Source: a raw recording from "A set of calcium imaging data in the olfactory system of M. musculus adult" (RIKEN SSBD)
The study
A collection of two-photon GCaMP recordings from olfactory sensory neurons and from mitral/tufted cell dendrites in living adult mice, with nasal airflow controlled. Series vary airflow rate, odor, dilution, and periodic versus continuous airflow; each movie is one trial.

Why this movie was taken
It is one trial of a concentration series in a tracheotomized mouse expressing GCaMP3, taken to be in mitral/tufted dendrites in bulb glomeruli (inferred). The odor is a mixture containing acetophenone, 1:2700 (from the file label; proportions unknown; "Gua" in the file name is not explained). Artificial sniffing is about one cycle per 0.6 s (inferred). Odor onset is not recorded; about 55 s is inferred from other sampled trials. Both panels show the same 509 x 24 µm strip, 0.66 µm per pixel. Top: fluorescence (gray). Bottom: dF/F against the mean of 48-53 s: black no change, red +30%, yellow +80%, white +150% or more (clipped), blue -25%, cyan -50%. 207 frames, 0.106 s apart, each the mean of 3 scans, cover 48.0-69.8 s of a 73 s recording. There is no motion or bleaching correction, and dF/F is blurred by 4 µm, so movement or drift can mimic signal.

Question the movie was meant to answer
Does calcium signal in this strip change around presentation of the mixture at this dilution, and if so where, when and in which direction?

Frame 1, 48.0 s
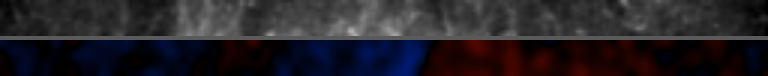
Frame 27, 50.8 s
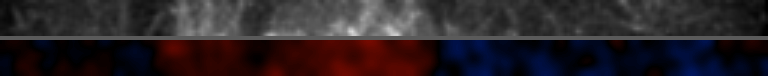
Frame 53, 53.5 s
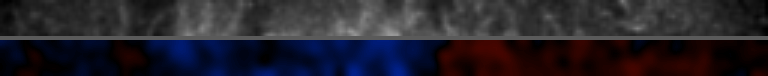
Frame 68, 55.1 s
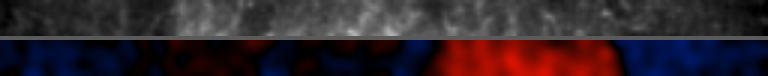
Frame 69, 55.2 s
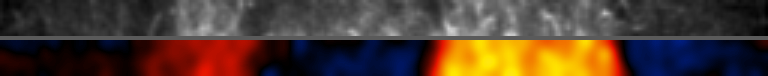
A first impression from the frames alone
Odor advances the sniff beat by about 0.2 s in two glomeruli, then releases it. Seen (frame-by-frame notes): before odor the middle unit peaks a little over 0.2 s after the first glomerulus and far tissue. During odor the middle unit and small tuft peak about 0.2 s earlier in the cycle, and the middle unit later returns to its old phase. The far tissue keeps its schedule before and after odor, so a change of pump timing is unlikely. Inference: odor-evoked input arrives at a different airflow phase from mechanical input, or excitation makes the tufts fire earlier in each cycle. Phase advance of excited mitral cells is known from other work, but here it appears reversibly at the level of whole glomeruli.

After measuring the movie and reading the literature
Odor makes two glomeruli peak earlier each sniff
In both trials examined, two spots in one mouse's olfactory bulb that pulse with every puff of air peaked about a third of a cycle earlier while odor was present, which is the kind of odor-driven timing shift that the dataset's probable source paper is about.

No airflow record, odor-without-pulses trial or sensory-axon recording exists for this strip, so what causes the timing change cannot be tested here. The timing change itself can.

Before odor, the units beat at the artificial sniff rate, about 1.67 Hz. With odor, the middle unit's peak moves from 0.515 to 0.294 s in the 0.598 s cycle and the tuft's from 0.506 to 0.305 s. This holds in 2 of 2 units and 2 of 2 trials from one mouse, and in every column bin, 16 of 16 and 7 of 7. Individual cycles agree: middle-unit peaks lie at 0.499 s (n=11) before, 0.270 s (n=8) during and 0.501 s (n=6) late after odor. Random pre-odor windows differ by at most 21 ms in these units.

The obvious artefacts fail. A beat of fixed phase on the measured odor envelope gives 1-9 ms. Shortening a simulated indicator's decay twentyfold gives at most 68 ms; real GCaMP is more complex. Gamma and fit choices barely matter. Three-scan averaging and smoothing act equally throughout. Sniff-locked motion is under 0.1 displayed pixel. A pump shift would move all units together, but the far tissue moves later, by 53-69 ms.

Three results go against the first reader's account. Only one of the two units is released: the tuft restarts weakly and stays 64-144 ms early, without drifting back. The far tissue keeps its schedule before and after odor, not during. And the leftmost tissue, although clearly excited, beats later, so excitation does not generally mean advance; its resting beat is, however, very weak. The first responder also advances, 80 ms at 1:2700.

The simplest reading is a resting beat replaced or overtaken by a larger odor-locked component at a unit-specific phase. Subtracting the pre-odor beat requires an added component two to three times as large. Whether it is earlier receptor input or earlier firing of disinhibited mitral cells is undecided, and the mechanical origin of the resting beat is taken from the literature.

This is not a discovery. The file appears to belong to Iwata, Kiyonari and Imai (Neuron 2017), on mechanosensory-based phase coding of odor identity, which I could not open. The nearest paper I opened, PMC12506969, summarizes it: odors shift the phase of airflow oscillations, and the shift is lost without mechanical stimulation. PMC7378796 shows putative mitral cells advancing by about 60 ms when excited. Left unchecked are only the tuft's lasting offset and the opposite shifts of neighbouring tissue.

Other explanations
1. Pump timing moved during odor (about 3%). For: no airflow record. Against: M/T/E move earlier while F/L move later, by different amounts. One common shift cannot do this.
2. Slow trend, gain or indicator (about 3%). Fixed-phase synthetic with the measured envelope: 1-9 ms. Simulated fixed-phase drive with single-exponential decay shortening as much as 2.0 to 0.1 s: at most -68 ms. The model is simple, and more complex GCaMP kinetics were not simulated. First-order deconvolution leaves the shift unchanged, as it must, so it is not evidence.
3. Motion (about 1%). Sniff-locked motion 0.07 displayed px pre, 0.05 odor. Slow lateral drift of 0.1-0.5 displayed px exists but is far below unit width.
4. Mitral cells relieved of inhibition fire earlier (about 35% as a contribution inside the main explanation). Supported by single-cell work; not separable here.
5. Light from T spreading into M (about 2%). All 16 M bins shift similarly, up to the far side, and M turns on about 0.4 s after T.
6. Averaging, smoothing and display (about 1%). Three-scan averaging and spatial smoothing act equally at all times and cannot move phase with odor; gamma is excluded by refitting; clipping is 1.6% of T and 0.1% of M pixels.

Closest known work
Nearest opened: PMC12506969 (passages read). Same finding, reported second-hand from Iwata et al.; its own experiments are airflow discrimination.
PMC7378796 (passages read): putative mitral cells advance spikes from 268.6 to 206.7 ms after inhalation in excitatory odor responses; putative tufted cells do not. Same direction; single cells, freely breathing anesthetized mice, about 62 ms rather than 200-250 ms.
Iwata et al. 2017 Neuron (no PMC id found, not opened; cited in PMC12506969, PMC7378796, PMC13116878): apparently the source; odor-evoked phase shifts in M/T oscillations.
PMC3610170 (passages read): sniff-locked M/T glomerular signals; no odor phase shift in the passages read.
PMC13116878 (passages read): airflow-driven glomerular activity, citing Iwata.
PMC6597857 (opened, search terms absent): artificial inhalation imaging across bulb cell types.
Left as new: nothing in the main finding; only the tuft's persistent offset and the opposite shifts of neighbours are unchecked.

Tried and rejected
Slow-trend leakage: 1-9 ms. Faster indicator decay: at most -68 ms in a simple simulation. Fit choices and gamma: M stays within 5 ms in main. Clock error: about ±20 ms. Motion and clipping: small. Pump shift: contradicted by opposite movements.
Measurements against the first reader's wording: T not released; F later in 10 of 10 bins during odor; L later although excited; E also earlier, -80 ms at 1:2700 and -236 ms at 1:300, the latter with almost no beat left (amplitude 1.2) and so unreliable. Also, L's pre-odor beat is under 1 gray unit with nulls up to 57 ms. My pre-odor peak times differ between the movies by about 40 ms in every strong unit, so absolute phases are not comparable across files; only within-movie shifts are. The thin red stripe after odor was not pursued. Searches 9, 10, 11, 15, 17, 18 and 22 and papers opened in 20, 21, 23, 25 and 26 added no closer match.

